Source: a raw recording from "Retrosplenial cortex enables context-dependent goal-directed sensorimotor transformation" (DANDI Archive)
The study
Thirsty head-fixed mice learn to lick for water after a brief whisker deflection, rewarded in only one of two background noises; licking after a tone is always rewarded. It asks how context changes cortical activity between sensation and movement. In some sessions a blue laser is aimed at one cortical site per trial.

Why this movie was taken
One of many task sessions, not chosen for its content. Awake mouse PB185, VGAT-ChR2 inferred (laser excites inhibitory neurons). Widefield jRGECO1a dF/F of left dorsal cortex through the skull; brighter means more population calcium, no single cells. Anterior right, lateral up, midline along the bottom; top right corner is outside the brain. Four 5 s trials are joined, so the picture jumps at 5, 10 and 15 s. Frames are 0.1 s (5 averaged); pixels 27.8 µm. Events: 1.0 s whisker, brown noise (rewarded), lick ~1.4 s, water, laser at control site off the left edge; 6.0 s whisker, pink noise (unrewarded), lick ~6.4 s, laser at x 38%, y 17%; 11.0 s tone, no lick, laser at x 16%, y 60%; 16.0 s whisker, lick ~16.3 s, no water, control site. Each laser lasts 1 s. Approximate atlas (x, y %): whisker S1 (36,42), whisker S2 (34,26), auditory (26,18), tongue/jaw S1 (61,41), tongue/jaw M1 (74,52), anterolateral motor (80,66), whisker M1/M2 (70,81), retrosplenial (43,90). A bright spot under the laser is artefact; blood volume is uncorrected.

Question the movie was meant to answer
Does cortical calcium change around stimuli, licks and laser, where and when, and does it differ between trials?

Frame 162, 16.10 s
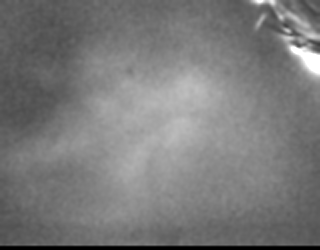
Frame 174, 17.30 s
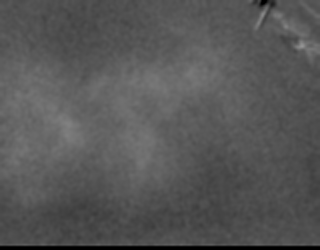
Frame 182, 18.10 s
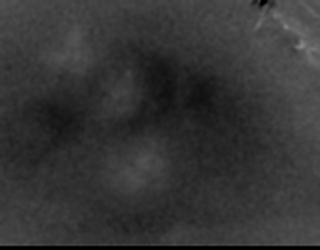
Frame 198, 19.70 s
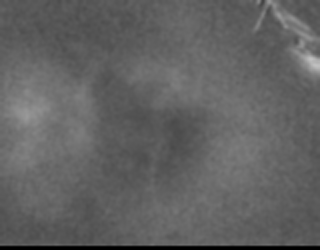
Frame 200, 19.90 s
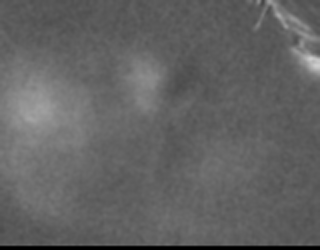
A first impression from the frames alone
A spontaneous sensorimotor low reaches the display floor, as the optogenetic silencing does. With no laser on, sensorimotor cortex sinks from 17.6 s into a broad low that reaches the bottom of the display range at 18.7 s. The crescent beside the posterior laser (11.3-11.9 s) also approaches that floor but covers less cortex. The spontaneous low starts near tongue/jaw S1, spreads over about 1 s, and recovers medially and frontally first; lateral facial cortex and a posterior lobe are still dark at 19.3 s. The order of spread and the fast steps (notes: 2-3% within 0.1 s) suggest near-complete, coordinated loss of spiking, perhaps a sleep-like down state or arousal drop after failed reward. Delayed blood volume after the lick surge could deepen it. Spreading depolarization is unlikely, because in general it travels only a few mm per minute.

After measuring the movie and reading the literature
Mouse cortex dims broadly after an unrewarded lick
In one trial, much of a mouse's sensorimotor cortex dimmed for just over a second, starting about a second and a half after an unrewarded lick, with brief shifting dips that look like the slow activity swings known from quietly resting animals; what caused it, and whether firing stopped, could not be tested.

What is missing comes first: no haemodynamic correction, unclipped raw-rate signal, spikes, whisker or pupil trace was available, so cause and firing are untested.

The dimming itself is seen. About 1.5 s after an unrewarded lick, with no laser on the brain, 56% of the masked field lies more than 2.5% below the clip baseline at 18.7 s. It begins in tongue/jaw S1, extends over about a second, and leaves medial and frontal cortex first. A low this long occurs in 1 of 21 laser-free blocks; the next deepest is about half as deep and is from the same mouse.

It has two parts. Smoothing over 0.3 s leaves a slow sink to about -2%. Riding on it are short troughs at 18.4, 18.7, 19.0 and 19.3 s with changing maps and rapid partial rebounds: only 8.7% of pixels stay below -2% through 18.2-19.2 s, although 72% visit it. The 0.3 s repeat is the strongest of 20 trials, but was found after looking, in one trial, and may be aliased.

Is it as deep as silencing? In pixels darkened by the trial-3 laser the spontaneous troughs are deeper (-3.7%, clipped, versus -2.8%). Those pixels surround the illuminated spot, and zero is only a clip percentile, so this does not show silence.

Failed reward is not needed. In this clip 1 of 2 unrewarded licks was followed by a low. The same mouse shows a shorter low with a correlated map (r = 0.74) after a whisker stimulus without a lick, and another mouse, probably without ChR2, shows broad lows of about one frame; three movies show none comparable.

I favour a long bout of the large, slow, regional activity swings of quiet wakefulness (about 60%), known from mouse barrel cortex (PMC6331430) and compatible with structured 0.4-4 Hz calcium in awake mice (PMC5648115). Blood volume may well shape the slow part; it cannot alone make steps of 2-3% in 0.1 s, and the single comparable lick surge had no undershoot. Against my reading: 22 of 25 still, laser-free half-second windows show no low, and the animal was no stiller than usual. No vessel imprint, typical corner motion and small changes at the edge speak against artefact.

The source paper analyses the first 120 ms after stimuli and, in the passages read, does not describe such lows; its figures could not be seen. What is left as new is one event in one mouse.

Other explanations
1. Blood-volume undershoot after the lick surge: as a contributor to the slow part about 50%; as the sole cause about 8%. For: no correction; smooth sink 1-2 s after the surge; map resembles the inverted surge, r = 0.63; GFP controls show comparable fluorescence changes (PMC12119086). Against sole cause: 0.1 s area-by-area steps; no vessel pattern; trial 1 has an equal surge (peak 3.43 versus 3.58%) but 2-3.5 s means of +0.97 versus -1.47%. Trial 1 is one control, and was rewarded.
2. Micro-sleep or OFF periods with near-complete loss of spiking (about 12%). For: floor-deep, coordinated, 3.3 Hz-like, and of unmatched duration. Against: mouse licked about 1.5 s before; patchy; 8.7% of pixels stay low. Silence cannot be read from a relative, clipped scale.
3. Specific response to failed reward (about 7%). For: follows 1 unrewarded lick. Against: absent after the other; a like low occurs without lick. n = 2 is too small.
4. Motion, lamp or splice (about 3%). Against: typical corner motion, area-shaped maps, small change at edge, no join between 16 and 20 s.
5. Lingering laser (about 2%): off-edge control site, ended 17.0 s; same site in trial 1 gave no low.
6. Aliased lick or pulse rhythm (for the 0.3 s repeat only, about 10%): rhythms near 6.7 or 13.3 Hz alias to 3.3 Hz; five-frame averaging attenuates but does not remove them. Maps are lobed, not vascular. Untestable without raw frames.
7. Spreading depolarisation: effectively excluded, rebounds take 0.1 s.

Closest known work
Nearest: PMC6331430 (opened by passages), review The Cortical States of Wakefulness, partly from the same EPFL laboratory: in still awake mice barrel cortex shows large low-frequency (1-5 Hz band) membrane-potential swings, reduced on whisking, with states varying across areas. Same: slow, large, regional swings in the awake animal. Differs, and what is left as new: a roughly 1 s widefield low with a dip train after a lick, seen once.
PMC5648115 (opened by passages): transcranial GCaMP6 with haemoglobin correction; 0.4-4 Hz calcium has detailed regional structure in wakefulness. Differs: no awake spectral peak (the ~1.5 Hz peak is under anaesthesia), no single lows.
PMC12119086 (opened): GFP controls show haemodynamic changes comparable with sensor signals across dorsal cortex; bears on rival 1. Differs: locomotion and visual onsets.
PMC13313688 (source, opened by passages): laser-driven decreases, not spontaneous ones.
Abstract only: PMC12632314, OFF periods imposed optogenetically in awake mice; PMC12894671, 5-Hz bouts in awake visual/retrosplenial cortex by voltage imaging; PMC8285666, task-evoked orofacial suppression. They differ in cause, area or timing.

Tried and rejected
Reward-failure specificity: unsupported, 1 of 2. Whole-frame light, motion, vessel shadows: not supported. Pure delayed blood volume: one control trial without undershoot. My earlier statement that this is only a train of dips and not a sustained low was too strong: smoothing shows a slow low beneath the dips. My earlier use of a quiet corner as evidence for a specially quiet state was also too strong: corner motion is merely typical.
First floor counts in other movies were invalid because their borders are blank; repeated with masks and a common -2.5% cut-off. The area column printed in a check is fraction of mask, not mm2, and is not used.
Processing: joining cannot make it (no join between 16 and 20 s). Subtracting each pixel's clip percentile only moves zero, but sets where the floor falls. Clipping hides the true depth and flattens troughs; 5-frame averaging could alias a faster rhythm to 3.3 Hz; movies were compared at different floors, hence a common cut-off, and rec_16213990 at 0.15 s frames could hide a 0.3 s train.

